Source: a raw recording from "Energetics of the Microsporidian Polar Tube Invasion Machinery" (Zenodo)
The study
The authors examine the energetics of the polar tube, the invasion machinery of microsporidia. Live Anncaliia algerae spores are filmed in a polar tube firing (germination) assay, in media thickened with 0, 0.5, 1, 2, 3 or 4% methylcellulose, which raises viscosity.

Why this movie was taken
It is one recording of many, collected so that individual spores can be compared across viscosities. This is spore 2 of the 0% control. There is one greyscale channel, high-speed transmitted light (exact contrast method uncertain), with no fluorescent marker: brightness reflects refraction and focus. The field is 37.3 by 25.0 µm, 0.1524 µm per pixel. There are 336 frames, 7.59 ms apart (about 132 per second), covering 0 to 2.54 s. Time 0 is only the clip start; the germination trigger, its timing and the temperature are unknown. The authors cropped the clip in space and time around one spore, and other spores and their tubes may be in view. Even frame spacing is assumed because some file timestamps are irregular. Frames were lightly smoothed, and a fixed contrast curve boosts faint detail. No scale bar or clock is printed.

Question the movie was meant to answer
In control medium without thickener, what, if anything, do the spore and its polar tube do during the clip, when, and how fast?

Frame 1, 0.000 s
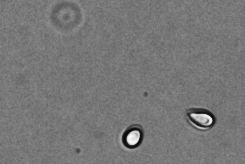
Two *Anncaliia algerae* spores lie at rest, both apparently still loaded, since each keeps a highly refractile interior and neither has a polar tube outside its wall. A microsporidian spore is a dormant parasite cell inside a stiff protein and chitin coat. From other work, its polar tube is anchored at the anterior end and coiled around the cell contents, with a membrane stack, the polaroplast, in front and a vacuole behind. On germination, pressure is thought to build, probably through water uptake. The coat gives way at its thin anterior end, and the tube shoots out, probably turning inside out as it goes, to a length many times that of the spore. The infectious sporoplasm and its nuclei then squeeze through it, normally into a host cell.

Here there is no host and no thickener, so the tube would push only against watery medium, the low-drag reference for the viscosity series. The right-hand spore, about 4 µm long, lies on its side and tapers to one end, probably its anterior. A curved boundary inside the broad end may be the posterior vacuole. The rounder neighbour is probably tilted. The faint ringed body far from them is out of focus and could be another spore. Triggering may already have begun inside, but nothing here shows it.

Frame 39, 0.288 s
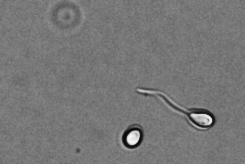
The right-hand spore has germinated: its polar tube bursts from the tapered end, confirming that end as anterior. The tube is absent at 0.190 s and shows as a stub by about 0.205 s. For roughly 40 ms it only creeps, at about 30 µm/s, to some 2 µm at 0.243 s. It then speeds up frame by frame, to roughly 200 to 240 µm/s between 0.266 and 0.281 s, and reaches about 9 µm at 0.288 s, over twice the spore's length. The average over the last 45 ms is about 150 µm/s. Pressure inside the coat probably drives this, with the tube everting so that new material is added at the tip; the slow start may be the coat or the first fold of tube yielding. Speeds up to 300 µm/s are reported for this species (PMC10468886).

The tube leaves straight along the spore's axis, then bends about midway, so its path is not rigidly ballistic. The spore does not visibly recoil, probably because it sticks to the glass. Its contents start to rearrange as the stub appears, and the dark boundary in its broad end thins, probably as the coiled tube unpacks and leaves. The interior stays refractile, so there is no clear sign that cargo has left. The neighbour's interior does not change, so firing is set by each spore's own state.

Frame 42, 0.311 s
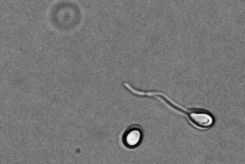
The right-hand spore is still firing. Its polar tube gains about 2 µm in 23 ms, reaching roughly 11 µm at an average of about 90 µm/s, slower than the earlier 150 µm/s. Extension looks uneven: the tip gains only about 0.3 µm by 0.296 s, then nearly 0.9 µm in each of the next two frames (about 115 µm/s). That dip could be a brief hesitation or an irregular frame interval.

The proximal shaft and its bend stay in place while the tip advances on a new heading, making an S-shape. This fits eversion at the tip, where new wall is laid down beyond tube already outside, rather than a finished tube sliding out from the base. The distal shaft still flexes, shifting sideways by roughly 0.25 µm onto a spot that had lain beside it. The dark gap there is therefore probably a particle or overlap, not a break.

The spore's contents are still rearranging strongly, while the neighbour's interior is unchanged. That probably reflects the coiled tube unpacking as it leaves. The body stays refractile overall, so sporoplasm transfer is not evident, and the neighbour remains ungerminated.

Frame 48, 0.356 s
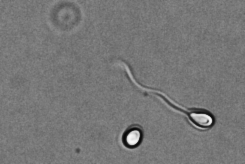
The right-hand spore keeps firing, but the already extruded distal tube now swings sideways as well as growing. Its length rises from about 11 to 14 µm, averaging roughly 70 µm/s, so extension has slowed further. This is a minimum, because the fading tip is probably leaving focus.

The tip creeps forward until 0.334 s. The distal half then blurs and nearly vanishes at 0.341 s, and by 0.349 s lies on a steeper course. The tip moves about 2.4 µm in those 15 ms, but the tube gains only about 0.9 µm, so most of that motion is swing. Probably the tube was held by glass or a particle, bent as growth loaded it, then slipped free. Release of wall stress or an internal pressure change could also bend it.

The tube has lifted off a dark spot that stays put, confirming that the earlier gap was a particle. The spore remains refractile, giving no sign of sporoplasm exit.

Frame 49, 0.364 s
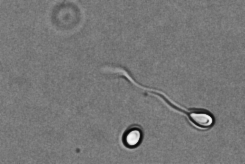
The right-hand spore is still firing, and the flexible outer part of its polar tube swings back toward the shallower course it held before the previous kick. Beyond the stationary particle, the shaft shifts sideways by up to about 1.2 µm in 7.6 ms, while the proximal half stays fixed, probably stuck to the glass or steadied near its anchor in the spore. At this size, water damps motion almost at once, so the tube cannot be coasting. Elastic stress, tip growth against an obstacle or pressure changes probably drive it. The reversal weakens the earlier idea of a single slip free.

The tube lengthens from about 14 to 15 µm, nominally 130 µm/s, so the slowing is not steady. The last 3 µm is blurred by defocus or motion, and one frame interval gives only a rough rate.

The spore stays refractile and the neighbour loaded, so cargo exit is still not evident.

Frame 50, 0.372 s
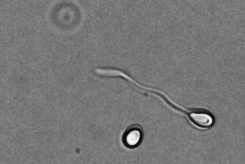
The right-hand spore is still extending its polar tube, while the outer half relaxes from its last swing. The tip advances about 0.9 µm in this frame. Because the S-bend opens at the same time, the tube itself gains only about 0.6 µm, reaching nearly 16 µm at roughly 80 µm/s. The distal bend softens and shifts outward by about half a micrometre, whereas the proximal shaft barely moves. This fits a flexible tube easing stored bending while eversion probably continues at its tip, although slight realignment by internal pressure could look similar.

The last 3 µm, faint one frame earlier, now has clear edges and a blunt end. The tube was therefore intact and had probably tilted out of focus or blurred by moving. Its extra apparent width could be the folded wall of an everting tip, but residual defocus is as likely.

The spore keeps its refractile contents, so sporoplasm exit is still not evident.

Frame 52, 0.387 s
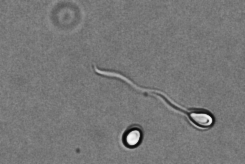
The right-hand spore keeps firing, and its polar tube now turns sharply at the tip. The tube adds roughly 1.2 µm in 15 ms, reaching about 17 µm at around 80 µm/s, so the recent pace holds. A small hook at 0.379 s lengthens by 0.387 s into a segment just over 1 µm long, about 50° off the shaft's course. This new segment grows while the shaft just behind it shifts much less, which supports eversion adding wall at the tip. Contact with the glass or uneven wall stiffness could steer it, but no obstacle is visible. The segment's faint end probably tilts out of focus, so the length is a minimum.

Behind it, the S-bend keeps relaxing, by about half a micrometre, back toward the particle. The broad distal stretch has sharpened and narrowed, so its earlier width was probably defocus rather than an everting fold.

The spore stays refractile, with no evident cargo exit.

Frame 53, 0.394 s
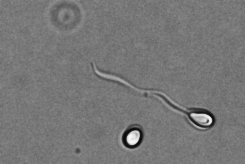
The right-hand spore is still firing, but its polar tube gains little here and mostly relaxes its bend. The tip advances only about 0.3 to 0.4 µm in 7.6 ms, nominally 40 to 50 µm/s against about 80 just before, for a total near 17.5 µm. A gain this small is close to measurement error, and one short interval may not be a true slowdown.

The span between the particle and the hook shifts sideways by about 0.6 µm and flattens, bringing the shaft up against the particle. The hook's elbow and the proximal shaft barely move, so the span bends between two nearly still regions. Stored elastic stress or a pressure change probably drives this, and the near-still hook may be dragging on the glass. The elbow rounds while the hook keeps its heading, so that turn is flexible rather than a fixed kink. The hook's clearer end suggests some apparent growth is improved focus.

The spore stays refractile, with no evident cargo exit.

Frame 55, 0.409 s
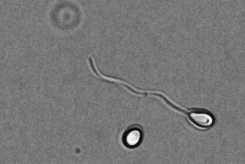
The right-hand spore is still firing, and its polar tube resumes faster growth after the brief lull. The tube gains about 1 µm in 15 ms, roughly 65 µm/s, and reaches about 18.5 µm. The tip moves about 0.3 µm in the first interval and 0.6 µm in the second, keeping its heading.

The segment beyond the elbow lengthens from about 1.4 to 3.3 µm, more than the tube itself grows. The elbow accounts for the rest by shifting back toward the spore, mostly in the first interval, as the shaft behind it swings 0.3 to 0.4 µm sideways onto the stationary particle. The turn is therefore not fixed in the tube wall, and the elbow is not held by the glass. Eversion probably adds the length while elastic stress or internal pressure redistributes the bend.

The outer tube now shows the dark core of the proximal shaft, probably because it lies at a similar height. The spore stays refractile, with no evident cargo exit.

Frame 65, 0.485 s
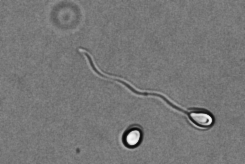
The right-hand spore is still extending its polar tube, but at well under half its recent pace. The tube gains roughly 2 µm in 76 ms, about 25 to 30 µm/s, and reaches about 20 µm. The tip averages a little under 30 µm/s until 0.447 s, then nearer 20 µm/s, so this slowing is sustained, unlike the earlier brief lulls. Falling driving pressure or greater friction along the longer tube could explain it, as could glass contact or growth out of the focal plane.

From about 0.447 s the tip turns toward the tube's earlier course, opposite to the previous bend, leaving a new segment about 1 µm long. The shaft behind has nearly stopped swinging, so this growth over a still shaft again supports eversion at the tip. The dark core now runs along most of the tube, probably because more of it lies level; the bright tip is probably at another height.

Inside the spore, the dark boundary in the broad end deepens and broadens from about 0.3 to 0.4 µm while the neighbour's interior stays constant. This could be the posterior vacuole, which swells during germination in other work (PMC10381864), filling space the tube has left. The body stays refractile, with no evident cargo exit.

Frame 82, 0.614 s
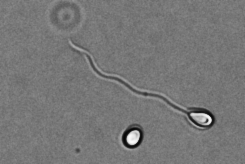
The right-hand spore is still firing, but its polar tube now creeps. It gains roughly 2 µm in 129 ms, about 15 µm/s, and reaches nearly 22 µm. The tip moves at about 25 µm/s until 0.531 s, then mostly about 15 µm/s without stopping. Deceleration therefore continues even in unthickened medium, probably from falling pressure or growing friction as tube material travels farther to the tip, though growth out of focus would also shorten the measured gain.

The segment beyond the last bend lengthens to over 3 µm. From about 0.546 s it swings by up to half a micrometre and its tip curves back toward the heading before that bend, so the youngest tube is still flexible. The older shaft eases only slightly, again consistent with eversion at the tip.

The dark boundary in the spore's broad end darkens further and sits slightly farther forward, consistent with a swelling posterior vacuole. The body stays refractile, so cargo exit is still not evident, and the neighbour remains loaded.

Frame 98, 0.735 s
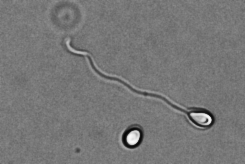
The right-hand spore's polar tube is coming almost to a standstill, although its youngest stretch still bends. The tube gains roughly 0.6 µm by about 0.675 s, slower than the earlier creep of 15 µm/s, then shows no clear gain by 0.735 s, leaving the visible length near 22.5 µm. In other work *A. algerae* tubes usually grow much longer, so this may be a stall or growth out of focus rather than a finished tube. Falling pressure or friction inside the tube are likely causes.

Beyond the last bend, the tube bows sideways by about 0.3 to 0.5 µm while its tip stays nearly still and turns more steeply. Probably the tip meets resistance and slow addition buckles the soft end, although relaxing wall stress could also do it. The older shaft is almost motionless.

The spore remains refractile, so cargo exit is still not evident, and its neighbour stays loaded.

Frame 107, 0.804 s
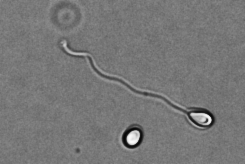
The right-hand spore's polar tube remains nearly stalled, but its soft outermost stretch keeps swinging and begins to turn at the very tip. The stretch beyond the last bend pivots sideways, carrying the tip about 0.6 to 0.8 µm in 69 ms, mostly after about 0.75 s. This motion runs largely across the tube's axis. Measured along its curve, the tube gains at most 0.3 to 0.4 µm, about 5 µm/s and close to measurement error, so visible length stays near 23 µm.

The tip is therefore not firmly pinned, weakening the earlier idea that it was held while the tube buckled behind it. Slow eversion, relaxing wall stress or uneven drag could drive the swing. From about 0.773 s the blunt end develops a small side hook, perhaps new wall emerging on another heading, although a tilt out of focus could look similar.

The older shaft hardly moves. The spore remains refractile, with no evident cargo exit.

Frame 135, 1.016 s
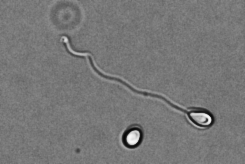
The right-hand spore's polar tube stays nearly stalled in view, while its hooked tip becomes a compact, rounded end and its soft outer stretch steepens. The tip hardly moves until about 0.87 to 0.91 s, then drifts roughly 0.6 to 0.75 µm by 1.016 s, about 5 µm/s. The curve behind it reshapes at the same time, so true lengthening is at most a few tenths of a micrometre and visible length remains near 23 µm.

The rounded end, nearly 1 µm across with a dark centre, probably shows the tube turning along the viewing axis, seen almost end-on. The earlier side hook was probably the start of that turn, so eversion could be continuing out of plane, hidden from this measurement. A local swelling or the first emerging sporoplasm could look similar, but the end does not keep enlarging and the spore stays refractile, so neither is established.

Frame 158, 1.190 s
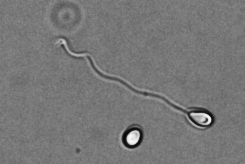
The right-hand spore's polar tube is probably still everting slowly, with its tip starting to show again after bending partly out of the focal plane. The compact end holds nearly still until about 1.11 s, then sinks roughly 0.3 µm by 1.160 s as the soft outer stretch bows. By 1.190 s it has shifted about another 0.3 to 0.4 µm, and a faint spur about 0.7 to 0.8 µm long projects beyond it, turned sharply off the tube's last heading and pointing away from the spore.

The spur favours the idea that the rounded end was a turn seen partly end-on, and weakens swelling or emerging sporoplasm. Visible length approaches 24 µm, but the spur cannot be read as a growth rate: tube made earlier out of focus may simply have tilted into view. Relaxing wall stress could produce that tilt without new growth.

The older shaft barely moves, and the spore stays refractile, so cargo exit is still not evident.

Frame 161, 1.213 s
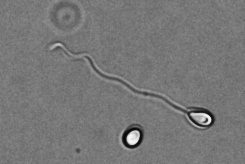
The right-hand spore's polar tube suddenly swings its soft outer end, opening the compact turn into a plainly continuous, bent tube. The rounded end and its dark centre fade through 1.198 s and are gone by 1.213 s, replaced by a smooth elbow and a clear, blunt terminal segment about 1.5 µm long. This strongly supports the earlier reading of a tube seen partly end-on, and argues against a swelling or emerging sporoplasm.

The tip moves about 1 µm in 23 ms, roughly 45 µm/s, but the elbow moves about 0.8 µm the same way, so most of this is swing and tilt rather than growth. The tube gains at most about 0.5 µm along its curve, reaching just over 24 µm, and some of that is probably older tube rotating into focus. Slow eversion building bending stress that then releases could drive the swing; wall relaxation alone could too.

The older shaft stays still, and the spore remains refractile, with no evident cargo exit.

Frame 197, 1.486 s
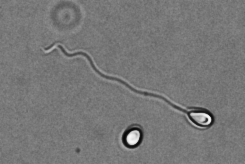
The right-hand spore is still extruding its polar tube, now at a slow creep. Beyond the last elbow, the terminal segment lengthens from about 1.5 to 2.3 µm by 1.350 s while that elbow stays nearly fixed. A faint spur then appears at its end around 1.42 s and reaches about 0.7 µm by 1.486 s, turned back sharply the other way. The visible tube gains roughly 1 to 1.5 µm in 273 ms, about 4 to 5 µm/s, reaching about 25.5 µm. The fastest tip shift, about 0.6 µm before 1.259 s, accompanies levelling of the outer span into focus, so part of it is probably tilt.

Growth past a steady elbow favours continuing eversion over relaxation alone, so the earlier near-stall was probably slow, partly hidden extension. The alternating bends could be a shallow helix seen in projection, perhaps reflecting the tube's former coiling, or successive deflections of a soft tip.

The older shaft is still. The spore stays refractile, with no evident cargo exit.

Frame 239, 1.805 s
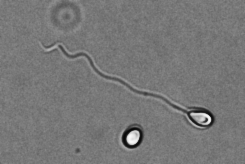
The right-hand spore is still everting its polar tube, at an even slower creep. Past a nearly fixed elbow, the spur lengthens from about 0.7 to 1.7 µm over 319 ms, averaging roughly 3 µm/s; the whole tube gains somewhat less, to about 26 µm. About half of that gain comes before 1.592 s; extension afterward is nearer 2 µm/s. Steady lengthening on one heading makes new wall at the tip more likely than tilt alone, although the faint end could still hide some length out of focus.

As the spur grows, the outer bends slip about 0.2 µm back toward the spore while the older shaft stays put. The soft outer tube is probably pushed back slightly as its tip meets resistance. Another reversal of heading, with the outer segments at different focus, fits the shallow helix idea, but repeated buckling would zigzag too.

The spore stays refractile, with no evident cargo exit, and its neighbour remains loaded.

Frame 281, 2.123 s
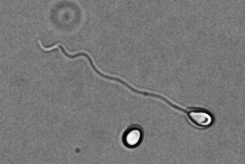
The right-hand spore's polar tube has nearly stopped lengthening in view. The tip shifts only about 0.2 to 0.4 µm in 318 ms, near 1 µm/s and close to measurement error, so visible length is about 26.5 µm. The last elbow moves about 0.2 µm and looks rounder than before, which fits a flexible bend easing its stress, though eversion too slow or too steeply tilted to measure remains possible. From about 1.82 s the terminal spur also becomes clearer, but the ungerminated neighbour changes contrast at the same moment, so a small shift in focus explains at least part of that clarity and perhaps some of the rounding.

The older shaft is still, as if its shape has settled. Driving pressure may now barely overcome friction inside the tube, so this could be a stall short of full extension. The spore keeps its refractile contents, with no evident cargo exit, and its neighbour remains loaded.

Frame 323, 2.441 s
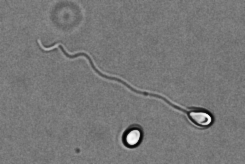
The right-hand spore's polar tube has essentially stalled, and even its soft outer end has now settled. The tip shifts by only about 0.1 to 0.2 µm in 318 ms, well under 1 µm/s and close to measurement error, so visible length stays near 26.5 µm. The outer bends hold their shape instead of straightening or swinging, so the tube has probably released most of its bending stress and taken a stable shape, or is lightly held by the glass.

About two-thirds of the visible length emerged within some 0.2 s of firing, and the rest took well over a second. Watery medium alone is unlikely to stop a tube this thin: two other control spores extend tubes of about 48 and 55 µm in the same medium. Lost driving pressure or internal friction is the likelier limit, although very slow or out-of-focus growth cannot be excluded. The spore keeps its refractile contents, so firing has not been followed by any evident cargo exit, and the neighbour remains loaded.

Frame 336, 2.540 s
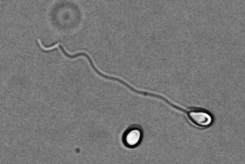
The right-hand spore's polar tube stays stalled to the end of the clip. Its tip and outer bends move less than about 0.1 µm in 99 ms, no more than flicker between frames, so any extension is below roughly 1 µm/s and visible length remains near 26.5 µm. The steady bends show that the tube has reached mechanical balance, but not whether tube material is exhausted or driving pressure is too low to push the rest out.

Over the clip, this spore began to extrude its tube near 0.20 s, crept, then burst out at up to roughly 200 to 240 µm/s, and slowed in stages to a standstill in unthickened medium. Its contents rearranged during the burst, and the body still looks refractile. That brightness does not prove the cargo is inside, because other control spores stay bright after firing long tubes. In other work, the sporoplasm emerges at the tip after the tube has extended, so an incomplete discharge would probably leave most cargo inside; some could already lie within the tube unseen. The neighbour never germinates here.

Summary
A microsporidian spore stores a coiled polar tube in a stiff coat. Pressure, probably from water uptake, is thought to drive the tube out, turning inside out, to deliver the sporoplasm. Both spores began loaded. The right-hand spore's tube emerged from its tapered, anterior end near 0.20 s, crept for about 40 ms, then burst out while the spore's contents rearranged. It reached about 9 µm at 0.288 s, 16 µm at 0.372 s, 18 µm at 0.409 s and 22 µm at 0.614 s, then crept to about 26 µm by 1.8 s and essentially stalled near 26.5 µm. New segments appeared on new headings beyond an almost fixed older shaft, which supports eversion at the tip. The outer tube stayed flexible: it swung sharply around 0.35 s and again near 1.2 s, when an apparently compact end opened into a bent tube, then settled by about 2.4 s. The spore stayed refractile, no sporoplasm was seen leaving, and the neighbour never germinated.

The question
Partly answered. The spore fires in control medium and projects a tube at least 26 µm long. Onset is bracketed by the frames at 0.190 s (no tube) and 0.205 s (stub). The tube first creeps at about 30 µm/s to 0.243 s, then accelerates to roughly 200–240 µm/s in single frames between 0.266 and 0.281 s, averaging about 150 µm/s from 0.243 to 0.288 s. Speed falls to roughly 65–90 µm/s, mostly, by 0.409 s, about 15 µm/s by 0.614 s, a few µm/s after about 1.2 s, and below 1 µm/s at 2.123–2.540 s. Defocus and tilt make lengths minima and late speeds uncertain. The movie does not show cargo delivery or why the tube stopped. One spore cannot establish a viscosity effect.

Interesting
First, the tube stalls at about half the length of two other control spores in this dataset, about 48 and 55 µm. This may be incomplete discharge: in *Vairimorpha necatrix*, 9% of germinations ended without sporoplasm release or tube shortening (PMC10931468). I am confident of the short, stalled tube, less of its cause. A refractile body does not settle where the cargo is, since other control spores stay bright after firing. Longer three-dimensional imaging with labelled nuclei and tube protein would test it.

Second, bends on the same side lie closer together toward the tip, roughly 7, 6 and then 4 µm apart at 2.540 s. Slower eversion may let the soft tip buckle more tightly, or a helix may be tilting. Confidence is moderate for the pattern, low for the cause. Three-dimensional tracking across many spores could separate them.

Third, the contents start to shift as the tube emerges, and the dark boundary in the broad end first thins, then from about 0.3 s deepens into a crescent. Most of the darkening comes by 0.6 s, while the tube is still growing; the crescent then widens slowly, from about 0.3 to 0.5 µm overall. Other control spores also develop a dark body inside after firing. The posterior vacuole, which swells during germination in other work (PMC10381864), may be filling space left by the tube. Confidence is high for the change, because the neighbour is steady during its fastest phase, and low for the mechanism. Vacuole dye and osmotic shifts would test it.

